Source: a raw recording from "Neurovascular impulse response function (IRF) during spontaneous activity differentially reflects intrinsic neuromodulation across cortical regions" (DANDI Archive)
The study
The authors image the dorsal cortex of awake, head-fixed mice through a wide-field microscope during spontaneous activity, and test whether the coupling between neuronal activity and blood vessels depends on neuromodulation and arousal, and differs across cortical regions.

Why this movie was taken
It is one of many resting-state recordings, not chosen for what it shows; there is no stimulus. Male Thy1-jRGECO1a mouse, one hemisphere, front up, midline at left. Four simultaneous panels of the same field, brighter meaning more, left to right: neuronal calcium (jRGECO1a dF/F, -3.5 to +7.1%); norepinephrine (GRAB-NE dF/F, -2.8 to +3.4%); total hemoglobin change (blood volume, -2.3 to +1.7 uM); deoxyhemoglobin change (-3.4 to +4.1 uM). Processed change-from-baseline movies, lightly smoothed, two frames averaged, 0.2 s per frame, 0 to 37.4 s; excerpt from the half of the run with most variable pupil. Single cells are not resolved; scale not recorded; black is outside the brain mask. In panels 1-2, vessel outlines or dimming as vessels dilate can be artefacts. Motion and bleaching were not corrected for this clip. Recorded pupil diameter (run median 0.37) rises from 0.34 to 0.51 at 12-13.5 s, returning to about 0.33 by 27 s; whisking (median 0.12) is mostly higher before 13.5 s.

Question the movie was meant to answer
How do calcium, norepinephrine, blood volume and deoxyhemoglobin vary over time and across the cortex, and how do they relate to each other and to pupil size?

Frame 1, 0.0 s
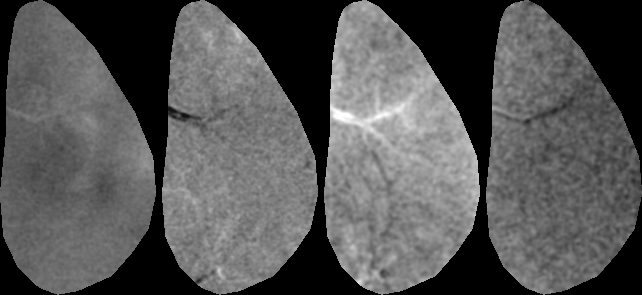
The dorsal cortex of one hemisphere is filmed here in an awake mouse. Thy1-driven jRGECO1a reports pooled calcium, and so spiking and synaptic drive, mainly from excitatory pyramidal neurons. GRAB-NE reports norepinephrine released by axons that, from other work, come from the locus coeruleus and spread widely. The hemoglobin signals report the blood supply. Usually, active neurons and their neighbours relax arteriolar smooth muscle within about a second or two; inflow outpaces oxygen use, so total hemoglobin rises and deoxyhemoglobin is washed out. Norepinephrine can oppose this by constricting vessels. With no stimulus, the recording tests how these signals vary together as arousal, read from the pupil, drifts.

At the start the cortex is near its baseline: calcium is almost even, with slightly quieter patches in central and posterolateral cortex, and norepinephrine is close to its mean. The vasculature is less neutral. A branching surface vessel from the midline carries extra blood while its lateral branch is low in deoxyhemoglobin, and deoxyhemoglobin is mildly low across the tissue. This probably reflects well-oxygenated inflow outlasting earlier activity, though one frame cannot show that. The same vessel's dark outline in the norepinephrine signal is probably hemoglobin absorption, not local transmitter loss.

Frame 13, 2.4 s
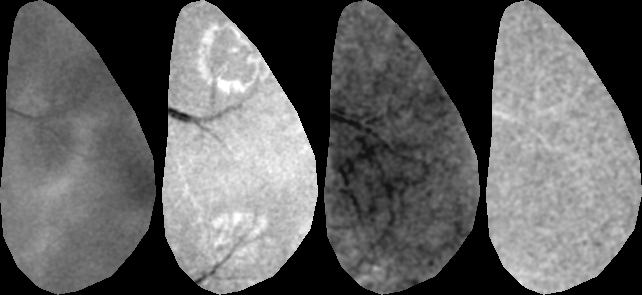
Neuronal activity moves between cortical areas within fractions of a second, and then the whole hemisphere changes its vascular and chemical state. Pyramidal-neuron calcium rises in central cortex by 0.4 to 0.8 s, then laterally. By 2.0 s lateral and frontal patches flank a quieter central band, and by 2.4 s they have faded, leaving a weak central arc.

Blood volume starts to fall by 1.4 s and has lost about 1.4 uM by 2.0 s, most in central cortex. Deoxyhemoglobin rises from 2.0 s, which fits constricted inflow with continued oxygen use. Norepinephrine is still slightly below its mean at 1.6 s, then climbs almost everywhere by 2.4 s. Blood volume therefore falls first, so this GRAB-NE rise did not start the constriction; a systemic or arousal-linked swing is likelier, and reduced hemoglobin absorption may inflate GRAB-NE. The sharp frontal ring is probably optical, or dense sensor expression.

The midline vessel loses its GRAB-NE shadow by 2.0 s as its blood volume falls, and is dark again relative to tissue by 2.4 s as deoxyhemoglobin fills it. Absorption by its blood explains both.

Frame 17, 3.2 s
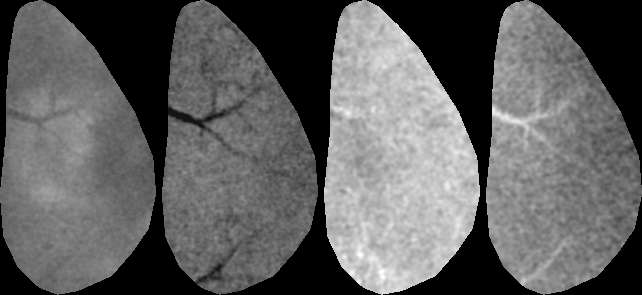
Blood refills the hemisphere within 0.8 s. Total hemoglobin goes from low to high, with central cortex filling last. Deoxyhemoglobin first overshoots, peaking at about 2.6 to 2.8 s, then falls in tissue by 3.2 s, as expected if fresh arterial inflow washes it out. The midline tree stays high, so it is probably a vein carrying deoxygenated blood out, rather than the inflow route I suggested at the start.

Pyramidal neurons are active in a central arc that strengthens until about 3.0 s beside a briefly silent lateral area, then weakens. Because the refill reaches everywhere, local neurovascular coupling alone does not explain it; a systemic or arousal-linked vascular swing probably drives it. Central cortex may fill last because its neurons were the quietest about a second earlier, at 2.0 s, which is the delay expected of a local vascular response.

GRAB-NE falls below baseline as blood volume rises. Less norepinephrine could release constriction, but this mirror image strengthens the concern that hemoglobin absorption shapes the signal.

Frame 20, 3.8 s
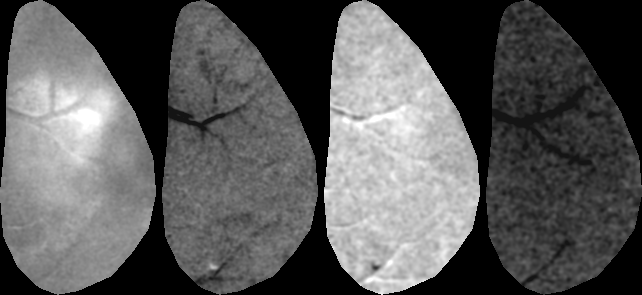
Highly oxygenated blood is now passing from the tissue into the draining veins. Blood volume peaks at about 3.4 s, strongest along the midline tree, and stays high while deoxyhemoglobin keeps falling across the hemisphere, so oxyhemoglobin must be rising. The washout clears the tree's lateral branches by 3.6 s, while the trunk near the midline still holds some deoxyhemoglobin, and reaches the trunk by 3.8 s. That order supports a vein draining toward the midline, although the paired bright and dark edges on the trunk's blood-volume signal suggest slight movement too.

Pyramidal-neuron calcium dips at 3.4 s, then ignites beside the vein's lateral branch at 3.6 s and is intense by 3.8 s, with a weaker rise across most of the cortex. The washout began before this burst, so the burst cannot have caused it; any vascular response of its own should come later.

GRAB-NE drops and recovers within about 0.4 s, probably too fast for norepinephrine clearance and sensor unbinding. It reaches its low 0.2 s after blood volume peaks, so hemoglobin absorption is likelier.

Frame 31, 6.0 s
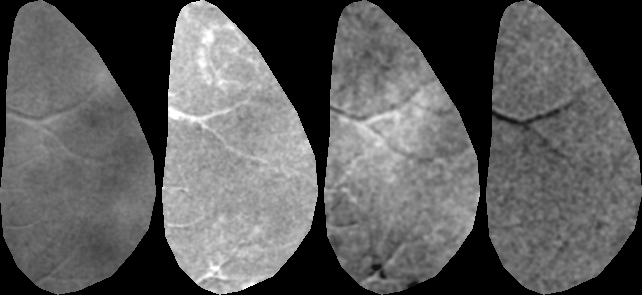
Pyramidal neurons in central cortex fire a large, coordinated burst, and a local blood supply response follows. Calcium recruits patches medial and posterior to the first hotspot by 4.2 s, fuses across central cortex by 4.6 to 4.8 s, stays high until 5.2 s, then collapses to baseline or below by 6.0 s; a lateral strip stays much quieter. This probably reflects recurrent sensorimotor excitation, perhaps with movement, followed by inhibition.

The refill has drained back to about baseline by 4.4 s. Blood volume then rises around the burst region at 5.2 to 5.6 s, reaching about 0.6 uM above the hemisphere average beside the vein's branch, and persists there at 6.0 s while frontal and posteromedial cortex lose blood. That place and delay fit functional hyperemia, now better evidence of local coupling than the earlier refill. Deoxyhemoglobin stays low, then returns toward baseline in tissue before the draining vein.

GRAB-NE rises unevenly, highest frontally at 6.0 s, where blood volume is lowest. Norepinephrine may constrict frontal vessels, but reduced absorption could exaggerate this contrast.

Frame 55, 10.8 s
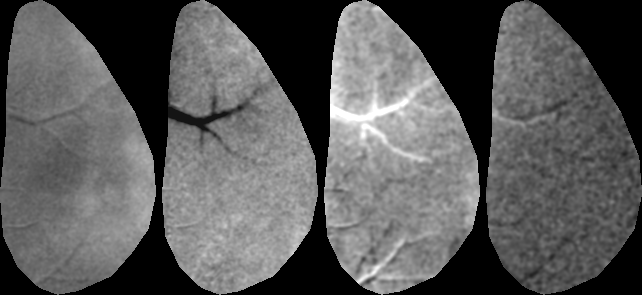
Blood volume drops and then rebuilds, while pyramidal-neuron activity moves between areas and draws blood to where it has been. At 6.8 s blood volume is low across much of the hemisphere and tissue deoxyhemoglobin has risen, probably because vessels reconstrict after the hyperemia. Refill is uneven and least in posterior cortex. Deoxyhemoglobin falls in tissue by 10.8 s, consistent with renewed oxygenated inflow.

Calcium favours medial cortex at 6.8 s, lateral patches at 7.6 s, the area beside the vein at 9.2 to 9.6 s, and posterolateral cortex, in a brief burst, at 10.2 s. Tissue beside the vein then gains about 0.6 uM of blood over the hemisphere average by 10.2 to 10.6 s, roughly a second after its neurons fired, which fits another local hyperemia. Overall calcium also climbs as the pupil slowly widens, to 0.44 by 9 to 10.5 s.

The vein fills strongly by 10.0 s with only modest deoxyhemoglobin gain, so it probably holds more oxygenated blood, perhaps by distending. Its deepening GRAB-NE shadow makes absorption the stronger explanation of its outline. Tissue GRAB-NE shows only a brief, mainly posterior rise at 8.4 to 8.6 s.

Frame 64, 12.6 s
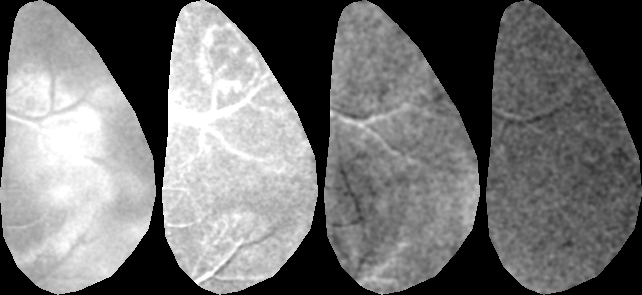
A state of raised arousal builds, and pyramidal neurons then fire together across central cortex near its peak. The recorded pupil has been widening since about 3 to 4.5 s and reaches its maximum, 0.51, at 12 to 13.5 s. Norepinephrine climbs from near its mean at 11.0 s to about 1% above it by 11.2 to 12.2 s, across the hemisphere and before the burst. Noradrenergic axons in other mice likewise rise ahead of pupil peaks (PMC5105162). By 12.4 s calcium ignites on both sides of the draining vein and in central and posteromedial patches, and by 12.6 s these largely merge, sparing far frontal and lateral cortex. This again suggests recurrent sensorimotor excitation, perhaps with movement.

GRAB-NE steps up further everywhere at 12.6 s. That single-frame step is probably partly optical, but the slower climb beneath it fits locus coeruleus release.

Blood volume falls between 10.8 and 11.4 s, as GRAB-NE starts to rise, so the order cannot show which leads. Deoxyhemoglobin rises toward baseline, then falls by 12.4 to 12.6 s, too early for hyperemia from this burst. A slender posteromedial vessel, dark at 10.4 s and fainter by 11.6 s, darkens again by 12.4 s, possibly an artery constricting.

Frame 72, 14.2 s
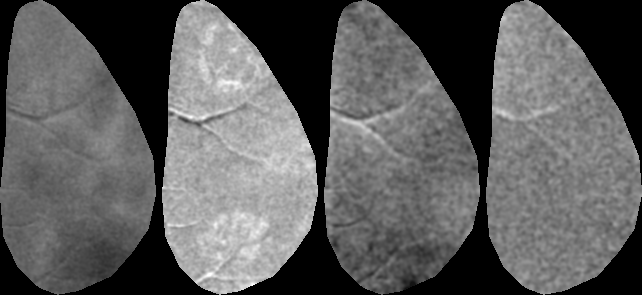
The aroused state outlasts the firing burst within it. Pyramidal-neuron calcium shrinks to foci beside the draining vein and in posterior cortex by 12.8 s, and most of the burst is gone by 13.2 s. A brief lateral focus at 13.6 s and a weak central one at 14.0 s follow, while posterolateral cortex falls silent, probably through inhibition after the burst.

GRAB-NE loses its one-frame step by 12.8 s, too fast for transmitter clearance, but stays about 1 to 1.8% above its mean across the hemisphere to 14.2 s. This plateau accompanies the wide pupil, as expected of sustained norepinephrine release.

Central blood volume recovers only slightly at 13.4 to 13.6 s as deoxyhemoglobin dips, then both reverse. This is weaker than the hyperemia after the earlier burst. The central neurons fired for about half as long and stood out less from the rest of cortex, so a smaller local response is expected even without norepinephrine restraining dilation. The slender posteromedial vessel is darkest at 12.8 to 13.2 s but fades by 13.6 s with GRAB-NE still high, so sustained norepinephrine alone does not explain it.

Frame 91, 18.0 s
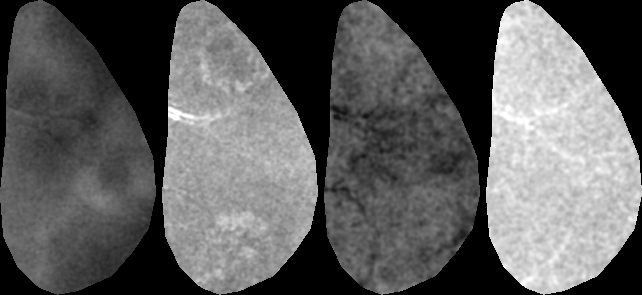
The vasculature constricts while arousal is still high, refills partly, then loses blood again. Blood volume falls from posterior cortex at 14.8 s to most of the hemisphere by 15.4 to 16.0 s, and slender posteromedial vessels and the draining vein darken too. Deoxyhemoglobin follows, peaking at 16.2 to 16.4 s. GRAB-NE has been raised for about four seconds by then, which fits norepinephrine constricting arteries, although a systemic swing is also possible. Tissue partly refills by 17.0 to 17.2 s, then central cortex empties by 18.0 s as deoxyhemoglobin rises sharply everywhere. Calcium there is below baseline, so reduced inflow is likelier than extra oxygen use.

The vein now shines in GRAB-NE as it loses blood, the reverse of 14.2 s, strengthening absorption as the cause of its outline. Tissue GRAB-NE jumps at 16.0 s with blood volume little changed from 15.4 s, then drops near baseline at 16.8 s as blood returns; these steps are probably too brief for transmitter alone. GRAB-NE is otherwise still raised, with the pupil at 0.44.

Pyramidal activity shifts from frontal cortex at 15.4 s to a frontolateral focus at 17.0 s and a strong lateral burst at 17.4 to 17.6 s, too recent to judge its hyperemia.

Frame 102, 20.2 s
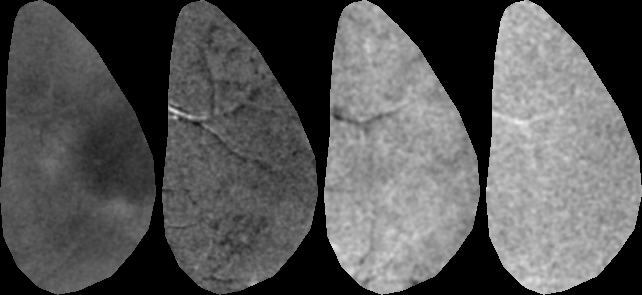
The cortex recovers from its constriction: deoxyhemoglobin peaks at 18.2 to 18.4 s, fills the draining vein's branches as used blood leaves the tissue, then eases by 19.2 s but stays above baseline. Blood volume returns first in frontal and lateral cortex by 18.8 to 19.2 s. The lateral focus active at 17.4 s holds 0.4 to 0.5 uM more than the hemisphere average about 1.5 s after it fired, as expected of functional hyperemia, but frontal refill has no comparable burst across that area before it, so wider relaxation probably contributes. Slender posteromedial vessels, probably arteries, and the vein stay depleted until 19.8 s. By 20.2 s tissue blood volume is high everywhere, abruptly enough to suggest a systemic swing.

Pyramidal activity passes from the lateral edge and a brief frontal patch at 18.8 s to central cortex at 19.4 s, then to a brief burst over medial and posterior cortex at 19.8 s; lateral cortex falls silent, probably through inhibition.

Tissue GRAB-NE drops at 18.8 and again at 20.2 s, with rebound between, as blood volume recovers in steps. Falling norepinephrine could permit dilation and suits the narrowing pupil, but steps this fast favour absorption.

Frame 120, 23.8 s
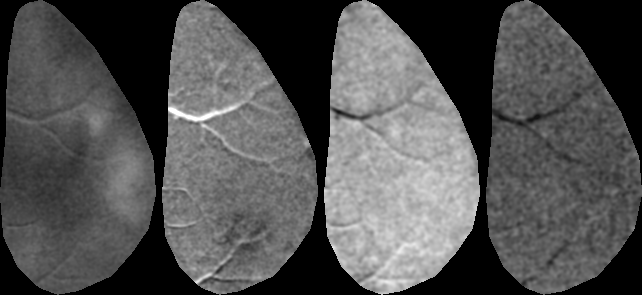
The hemisphere runs through another cycle of constriction and refill, with local activity shaping where blood goes. At 20.6 s posterior cortex, which burst at 19.8 s, holds the most blood, while lateral cortex, silent since then, holds the least; this delay fits local coupling on top of the swing. Oxygenated inflow clears the deoxyhemoglobin by 20.8 to 21.4 s. Blood volume then falls from 21.4 s, and slender central vessels, probably arteries, darken by 22.0 s before the vein empties most at 22.6 s, an order that fits arterial constriction reducing inflow and then venous volume. Deoxyhemoglobin peaks in tissue at 22.8 s as blood returns, and is washed out by 23.8 s.

GRAB-NE jumps everywhere only at 22.0 s, about 0.6 s after blood volume began to fall, so it did not start this constriction. No second pupil dilation is recorded, and a systemic swing with reduced absorption explains the step more simply. By 23.8 s GRAB-NE is back near its mean.

Pyramidal neurons burst laterally at 21.4 s, yet lateral blood volume still falls by 22.6 s, so the global constriction outweighs local hyperemia. Activity moves posteriorly at 22.6 s, then returns to foci in lateral cortex and beside the vein at 23.8 s, too late to have caused the refill.

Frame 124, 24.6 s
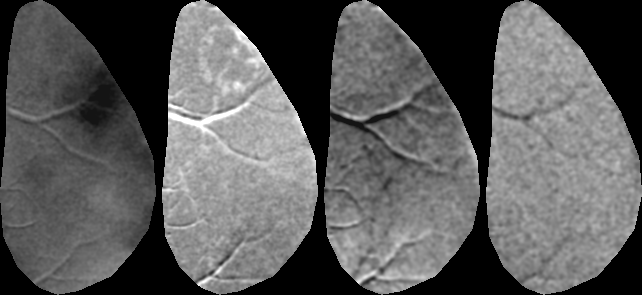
The hemisphere swings out of its oxygenated refill into another drop in blood supply. Blood volume is falling by 24.0 s and is low across frontal and central cortex by 24.6 s, while tissue deoxyhemoglobin climbs from 24.4 s. This fits reduced inflow with continuing oxygen use. The draining vein is still low in deoxyhemoglobin, as expected if it receives the tissue's blood late.

GRAB-NE jumps everywhere only at 24.6 s, after blood volume starts falling, so this step did not start the fall; lost absorption is the simpler reading. The vein's bright and dark edges, strong from 24.4 s, show slight brain displacement. Such displacement recurs about every two seconds without a matching GRAB-NE step, so it makes vein emptying hard to judge here but probably did not produce the tissue jump.

Pyramidal neurons beside the vein's lateral branch switch from active to silent at 24.0 s, and again after a brief lateral flare at 24.2 s, probably reflecting inhibition. The posterolateral patch outlasts them, and cortex there keeps more blood, possibly local hyperemia softening the fall.

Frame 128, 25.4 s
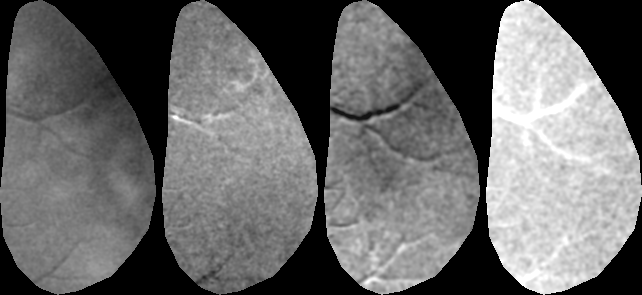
The hemisphere goes deeper into its oxygen-poor phase, and the draining vein now follows the tissue. Deoxyhemoglobin climbs steeply everywhere from 24.6 to 25.4 s while blood volume stays low in frontal and central cortex until about 25.2 s. Central pyramidal neurons are quiet at 24.8 to 25.0 s, so slowed inflow with continuing oxygen use is likelier than extra demand. The vein's trunk turns from low to high deoxyhemoglobin by 25.0 s and its lateral branch by 25.2 to 25.4 s, yet its blood volume stays low, so it must be losing oxyhemoglobin. Trunk before branch is not simple downstream transit; the thicker trunk probably just shows the change sooner.

Tissue refill begins by 25.4 s, most clearly posteriorly. GRAB-NE has already lost its jump by 25.2 s, while blood is still low, so total blood volume alone does not explain it; movement or changing oxygenation may contribute.

Calcium rises in a narrow central strip at 25.2 s, then in posterior and lateral patches, too late to have driven the refill.

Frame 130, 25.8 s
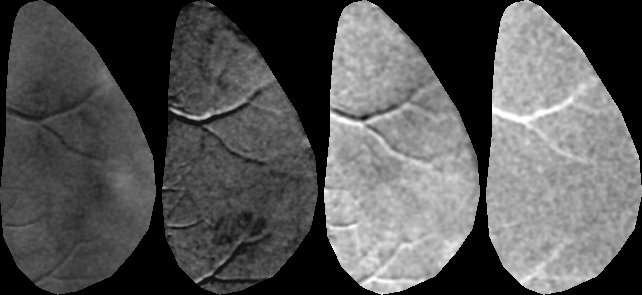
Blood refills the hemisphere and begins to relieve its oxygen-poor phase. Blood volume climbs through posterior and lateral cortex by 25.6 s and frontal cortex by 25.8 s, while tissue deoxyhemoglobin falls steadily but stays above baseline, as expected when relaxing arteries let oxygenated blood in. The draining vein still carries high deoxyhemoglobin, probably because it receives the tissue's used blood late. Cortex around the vein holds least blood, and the neurons beside its lateral branch had been the quietest over the preceding second or two, so weak local drive could explain the shortfall without a difference in supply.

Pyramidal neurons fall below baseline across most cortex at 25.6 s, most deeply beside the vein and posteromedially, sparing a lateral focus that fades by 25.8 s. This probably reflects inhibition or lost excitatory drive; the hemisphere-wide refill is not tracking current activity.

GRAB-NE drops below baseline everywhere by 25.8 s as blood returns, too abruptly for clearance alone, so absorption probably contributes. The darker posterior GRAB-NE patch has no matching blood-volume patch; it has followed the surrounding signal at greater amplitude, so it probably marks denser sensor expression rather than local norepinephrine loss.

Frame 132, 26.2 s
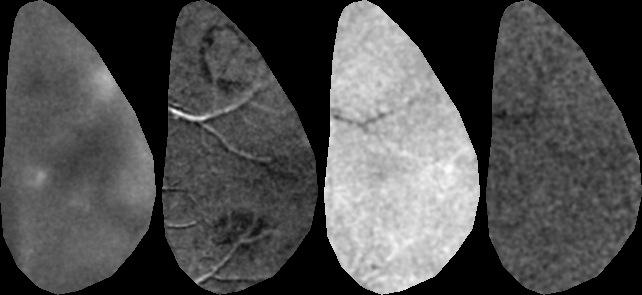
Oxygenated blood now washes out the oxygen-poor phase across the whole hemisphere. Tissue deoxyhemoglobin drops from above baseline to about baseline by 26.0 s and well below by 26.2 s, while blood volume stays high, so oxyhemoglobin must be rising. The draining vein lags: its thin branch fades first, the trunk is still visible at 26.0 s and cleared by 26.2 s, as at 3.6 to 3.8 s. So steep and uniform a fall suggests a systemic swing.

Pyramidal neurons recover from their silence, with foci in medial-central and frontolateral cortex by 26.2 s beside a still quiet central band. These start too late to cause the washout, but blood volume peaks near the earlier lateral focus, about half a second after it fired, probably as local hyperemia.

GRAB-NE stays low. The pupil does not explain this, since it widens slightly here, from 0.34 to 0.36. GRAB-NE barely changes as deoxyhemoglobin plunges, weakening my suggestion that oxygenation shapes it. The darker posterior GRAB-NE patch also persists, as expected if it marks denser sensor expression.

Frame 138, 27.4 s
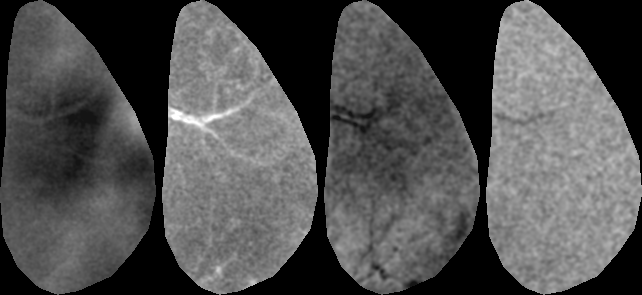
Arteries appear to constrict again, ending the oxygenated refill. Tissue blood volume has been draining since its 26.0 s peak; slender central and posteromedial vessels, probably arteries, darken by 26.8 to 27.0 s, and the tissue fall steepens at 27.0 to 27.2 s, most in frontal and central cortex. Deoxyhemoglobin is lowest in tissue at 26.6 s and in the vein from 26.4 to 26.8 s, then rises in tissue from 27.0 s, while the vein still lags at 27.4 s. Pyramidal neurons in central cortex fall silent only at 27.2 to 27.4 s, so their silence did not start the constriction, and extra demand cannot explain the deoxyhemoglobin there.

GRAB-NE recovers from its low at 26.6 s, when blood volume has already lost more than half of its peak rise. It therefore gives no evidence that norepinephrine started the constriction; the pupil is near its smallest, and reduced absorption is sufficient.

Firing shifts from the frontolateral focus to posterolateral cortex by 27.0 s. The posterolateral focus and much of posterior cortex keep more blood, possibly through local hyperemia, although its far lateral margin empties.

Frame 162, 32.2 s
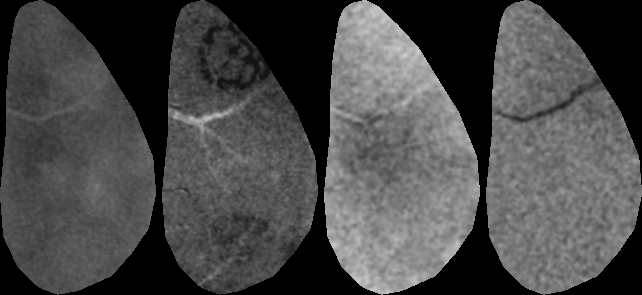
Arteries relax unevenly, and blood returns mainly to the areas whose neurons have just been active. Deoxyhemoglobin floods tissue and vein by 27.8 to 28.0 s, then eases as lateral and posterior blood volume recovers by 29.0 s. Central cortex stays depleted, its slender vessels dark, and by 30.6 s the vein empties too. Neurons there are far quieter than posterior ones, falling silent at 27.2 to 27.6 s and again at 29.2 s, and blood volume is lowest there about a second after each silence, so reduced local drive can account for the central deficit.

At 29.2 to 29.4 s calcium flares along the lateral edge and in a frontal patch, and lateral and frontal blood volume rises by 29.6 s. Calcium rises frontally and frontolaterally at 30.4 to 30.8 s, returns as a small focus at 31.4 s and fades by 32.2 s. Frontal blood volume peaks at 31.4 to 31.6 s, 0.6 uM above the hemisphere, as expected of functional hyperemia. By 32.2 s the vein is strikingly low in deoxyhemoglobin, so well-oxygenated blood is draining.

GRAB-NE swings while drifting down. It falls to 29.2 s, rebounds by 30.0 to 30.2 s as blood volume dips, and falls again as blood returns, so absorption fits the swings; the drift may be norepinephrine clearing while the pupil is small.

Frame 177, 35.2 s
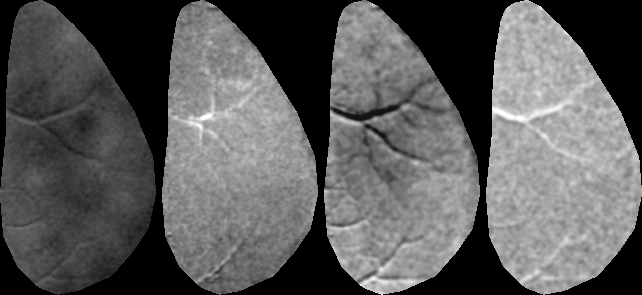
The oxygenated phase ends as inflow falls abruptly across the hemisphere, although pyramidal neurons had just fired. Calcium bursts in medial-central and posteromedial cortex by 32.8 s, fades by 33.2 s and reappears laterally at 33.6 to 34.2 s. It then falls below baseline beside the vein and posteriorly by 34.8 s, probably through inhibition.

Blood volume is highest at about 33.2 s. The posteromedial area that burst gains blood by 33.4 to 33.8 s, a modest response with the delay expected of hyperemia. Between 33.8 and 34.2 s blood volume drops by about 1 uM across most of the hemisphere while deoxyhemoglobin is still low, so oxyhemoglobin is lost first. Deoxyhemoglobin overtakes tissue by 34.8 s and fills the depleted vein by 35.2 s, when neurons are quiet, so reduced inflow is likelier than extra demand.

GRAB-NE flickers up at 33.6 to 33.8 s, falls back at 34.0 s, and makes its main rise from 34.0 to 34.6 s, after blood volume has dropped. This order does not support norepinephrine starting the constriction; reduced absorption is the simpler reading. Posterior cortex rises least and keeps more blood, which also fits absorption.

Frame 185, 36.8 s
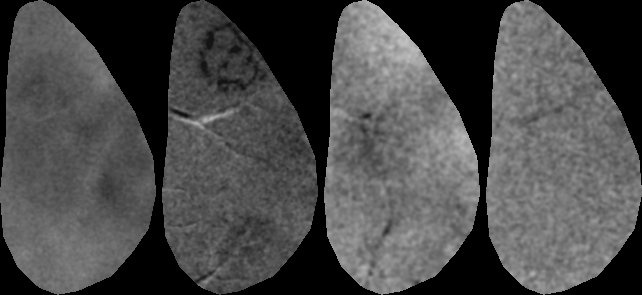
Arteries appear to relax and end the oxygen-poor phase before neurons become active. Blood volume begins recovering by 35.2 to 35.4 s and is back to its middling level across much of the hemisphere by 35.8 s, while pyramidal-neuron calcium is still low. Deoxyhemoglobin, still high at 35.4 s, then falls to near baseline by 36.6 s, in tissue and vein almost together. Central cortex beside the vein stays least filled; neurons by its branch had been among the quietest from 34.8 to 35.8 s, so weak local drive could explain it.

Pyramidal neurons recover along the lateral edge at 36.0 s, burst there at 36.2 s and fade by 36.6 s, leaving a silent posterolateral patch, probably through inhibition. Frontolateral blood volume is strongest at 36.6 s; hyperemia may add to it, but it was rising beforehand and frontal filling extends beyond the burst.

GRAB-NE loses its rise between 35.2 and 35.4 s, too fast for clearance, as blood volume recovers. It drops again from 35.8 to 36.2 s, when blood volume dips rather than rises, so absorption by total hemoglobin does not explain every step.

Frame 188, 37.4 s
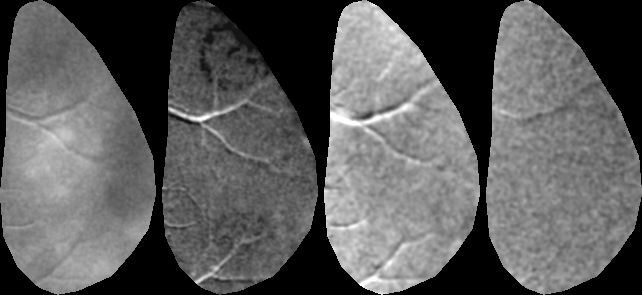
Pyramidal neurons end the recording with another coordinated burst, centred medially and sparing lateral cortex. Calcium, low at 36.8 s, edges up laterally by 37.0 s. It rises across medial, central and posterior cortex by 37.2 s and sharpens by 37.4 s into foci beside the vein's lateral branch and in central cortex, while a lateral strip goes quiet. The layout resembles the 3.8 s and 12.4 s bursts, but central calcium has so far reached only about 3%, less than half of either, and the clip ends before its peak can be known. Recurrent sensorimotor excitation with lateral inhibition or lost drive is probable.

Blood volume rises abruptly at 37.4 s, including in quiet frontal cortex, too soon and too widely for hyperemia from this burst; any local response would follow the clip. Deoxyhemoglobin dips at 37.2 s and then returns near baseline.

Tissue GRAB-NE changes by less than 0.5% between 37.0 and 37.4 s, too little and too briefly to establish norepinephrine release. The vein is bright in GRAB-NE both when its blood-volume signal is dark and when it is mostly bright, and paired edges now cross the calcium signal, so movement probably contributes to its outline and absorption alone fails there.

